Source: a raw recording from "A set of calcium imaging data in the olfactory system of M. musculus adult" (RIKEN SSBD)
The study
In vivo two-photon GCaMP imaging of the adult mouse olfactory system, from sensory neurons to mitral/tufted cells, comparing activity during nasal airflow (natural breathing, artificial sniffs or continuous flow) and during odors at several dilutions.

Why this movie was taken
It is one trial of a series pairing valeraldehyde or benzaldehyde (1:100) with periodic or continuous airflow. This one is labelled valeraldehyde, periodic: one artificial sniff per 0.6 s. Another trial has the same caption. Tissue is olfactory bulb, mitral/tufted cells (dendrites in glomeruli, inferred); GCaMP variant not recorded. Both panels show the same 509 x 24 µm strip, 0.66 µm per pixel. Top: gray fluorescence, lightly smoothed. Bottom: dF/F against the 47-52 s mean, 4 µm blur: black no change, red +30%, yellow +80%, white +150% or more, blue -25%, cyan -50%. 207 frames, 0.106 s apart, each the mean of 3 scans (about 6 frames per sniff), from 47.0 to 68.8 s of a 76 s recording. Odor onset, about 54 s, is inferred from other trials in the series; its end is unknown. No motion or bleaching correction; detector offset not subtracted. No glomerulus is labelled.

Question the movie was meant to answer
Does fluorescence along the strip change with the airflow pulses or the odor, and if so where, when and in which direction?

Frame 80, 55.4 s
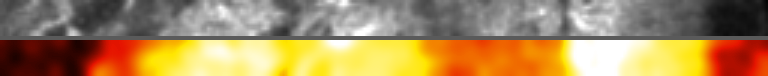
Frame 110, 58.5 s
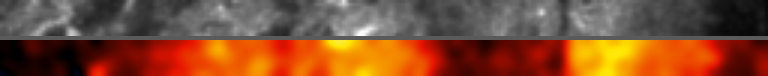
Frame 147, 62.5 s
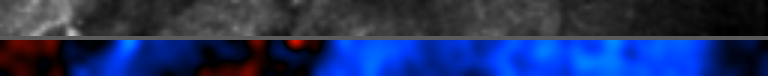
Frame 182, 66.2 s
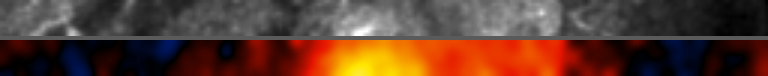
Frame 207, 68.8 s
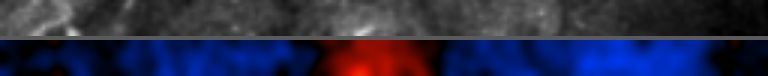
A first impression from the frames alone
The sniff response of the central patch builds over several sniffs after odor and settles well above its pre-odor size. Seen: central-patch peaks grow from about +10% at 62.6 s to about +65 to +70% by 65.0 s and stay high for several more sniffs, against roughly +15 to +25% before odor. The near glomerulus gains only modestly, and the enhanced region has sharp edges consistent with one glomerulus. The notes report the same in the companion periodic trials, with no rhythm at this stage in continuous airflow. Inference: a staged rise following silence suggests a lasting gain change (disinhibition, raised tuft excitability or sensitized sensory endings) or traces of odor delivered by each sniff.

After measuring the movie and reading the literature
Odor leaves one glomerulus more responsive to airflow
After a few seconds of odor and a brief silence, one patch of the mouse olfactory bulb that looks like a single glomerulus answers each artificial sniff about 1.7 to 1.8 times as strongly as before (4 of 4 sniffed trials, two odors, one field), while the adjacent patch gains only about 1.2 times; whether leftover odor causes this was not tested.

Moving air alone makes many glomeruli of the mouse olfactory bulb pulse with each artificial sniff. This series asks what odor does to that pulse; here I ask what odor leaves behind. The deciding tests, a measurement of leftover odor and an odor-free mock trial, do not exist in these files, so the cause is open.

What is seen is firm. A patch about 70 um wide, probably one glomerulus, falls silent after odor and then answers each sniff 1.68 to 1.81 times as strongly as before, in 4 of 4 periodic trials with two odors. The adjacent glomerulus gains only 1.17 to 1.26. The left region falls in 4 of 4 (0.68-0.90, one interval reaching 1.00), while the right region also rises (1.31-2.21), more after benzaldehyde. The patch is thus not the only place that changes. All movies seem to show one field, probably one animal.

The first reader's build-up needs correcting. The neighbor recovers over the same sniffs, and the patch's advantage is present in the first of them. A shared recovery and a local gain are mixed. The result does not come from frame averaging, gamma, offset or saturation: a sine fit gives 1.62-1.84, equal in dim and bright pixels.

Leftover odor is the main rival. Against it, the patch's timing moves 35-45 degrees during odor and returns to within 12 degrees of its pre-odor value in 4 of 4 trials, with a clock error of 3-6 degrees; the size is similar after two odors that drive the patch differently; and there is no consistent decay from 65 to 69 s. For it, benzaldehyde leaves a late, rising response at far right, and a weak dose could keep airflow timing.

One result counts against a simple gain change. If all drive above the silent floor were multiplied, the patch should settle near +0.4 in continuous flow. In 2 of 2 trials it stayed at or below +0.16. Either the change concerns pulses only, or continuous flow clears something, such as odor, that pulses do not.

My reading, at about even odds, is a local and short-lasting increase in the response to airflow pulses. Pre-odor size is equal in first and second trials, so it seems to fade. The nearest paper opened describes facilitation during odor, and others airflow locking; none reports this in the passages read. The likely source paper could not be opened. Mock trials with a photoionization detector, and imaging of sensory axons with tufts, would decide.

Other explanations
1. Residual odor carried by each sniff (about 30%). For: continuous flow shows no matching tonic rise in gain but could clear odor faster; benzaldehyde leaves a rising, late-phase (about +100 deg) response at far right (x = 640-695), also rising in Bz48; the right region gains differently by odor (1.3-1.4 valeraldehyde, 1.6-2.2 benzaldehyde). Against, in the center: timing returns to the airflow value, size does not follow odor or odor response, no consistent decay over 4 s. A weak dose might keep airflow timing, so this is not excluded.
2. Altered nasal airflow after valve switching, or nasal swelling (about 10%). Against a uniform change: the near glomerulus is the most airflow-driven before odor yet gains only 1.17-1.26, and the left region falls in 4 of 4 (one CI reaches 1.00). A local flow change remains possible.
3. Release of lateral inhibition in the bulb (about 10% alone; also one form of the best explanation).
4. Rest from adaptation in the silence (under 5%): would give a largest first sniff, and the near glomerulus rested equally.
5. Image artefact (under 3%): see tried_and_rejected.

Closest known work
Nearest opened: PMC8059884, glutamate imaging on mitral/tufted dendrites, reports responses that facilitate sniff by sniff during odor and some slow returns after it. Same: glomerulus- and odor-dependent change over sniffs. Left as new: a larger response to clean-air pulses after odor, in one glomerulus, after two odors.
Others opened, passages only:
- PMC7378796: sniff-locked sensory, mitral and tufted activity, cites Iwata; no after-odor gain seen.
- PMC13116878: glomerulus-specific basal activity, partly airflow-driven; odor on/off over minutes.
- PMC3610170: offset responses tied to sniff bursts in awake animals; here the sniff stays at 0.60 s.
- PMC5719977: adaptation to background odor.
- PMC6397952: concentration-step responses.
- PMC4585128 (no matching passage; abstract): habituation after 30 s of odor, opposite sign.
- PMC6030445, PMC12506969, PMC3027679: nothing matching.
Not opened: PMC6596515, airflow activity patterns (a check refused); Patterson et al. 2013 (cited), an unread lead on lingering activity after odor.

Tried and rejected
- Staged growth as special to the center: rejected; shared with the near glomerulus.
- Gain acting on all drive: not supported in 2 of 2 continuous trials.
- Carry-over to the next trial: not seen; pre-odor central amplitude 0.58/0.58 (54 and 55) and 0.55/0.54 (50 and 51). It is in each trial's own baseline units; interval unknown.
- Projection, averaging, excerpting: each frame averages 3 scans, about 5.6 frames per sniff. This lowers peaks but equally before and after; a sine fit gives the same gain. Gamma was inverted. Saturated center pixels after odor are 0.06-0.39%, which could only lower the gain. The excerpt stops at 68.8 of 76 s, so decay and the start of airflow are unseen.
- Offset: amplitudes compared in the same fluorescence units.
- Motion/focus: shift up to 1.8 px; left reference level after/before 0.996-1.059; center structure correlation 0.974-0.986. The near patch correlates less (0.88-0.935), so a small focus or pattern change there is not excluded.
- Phase in the earlier fit used each trial's own period; rechecked with bootstrapped clock error. Center-minus-near timing cannot separate the cases, since it stays +5 to +20 deg throughout.

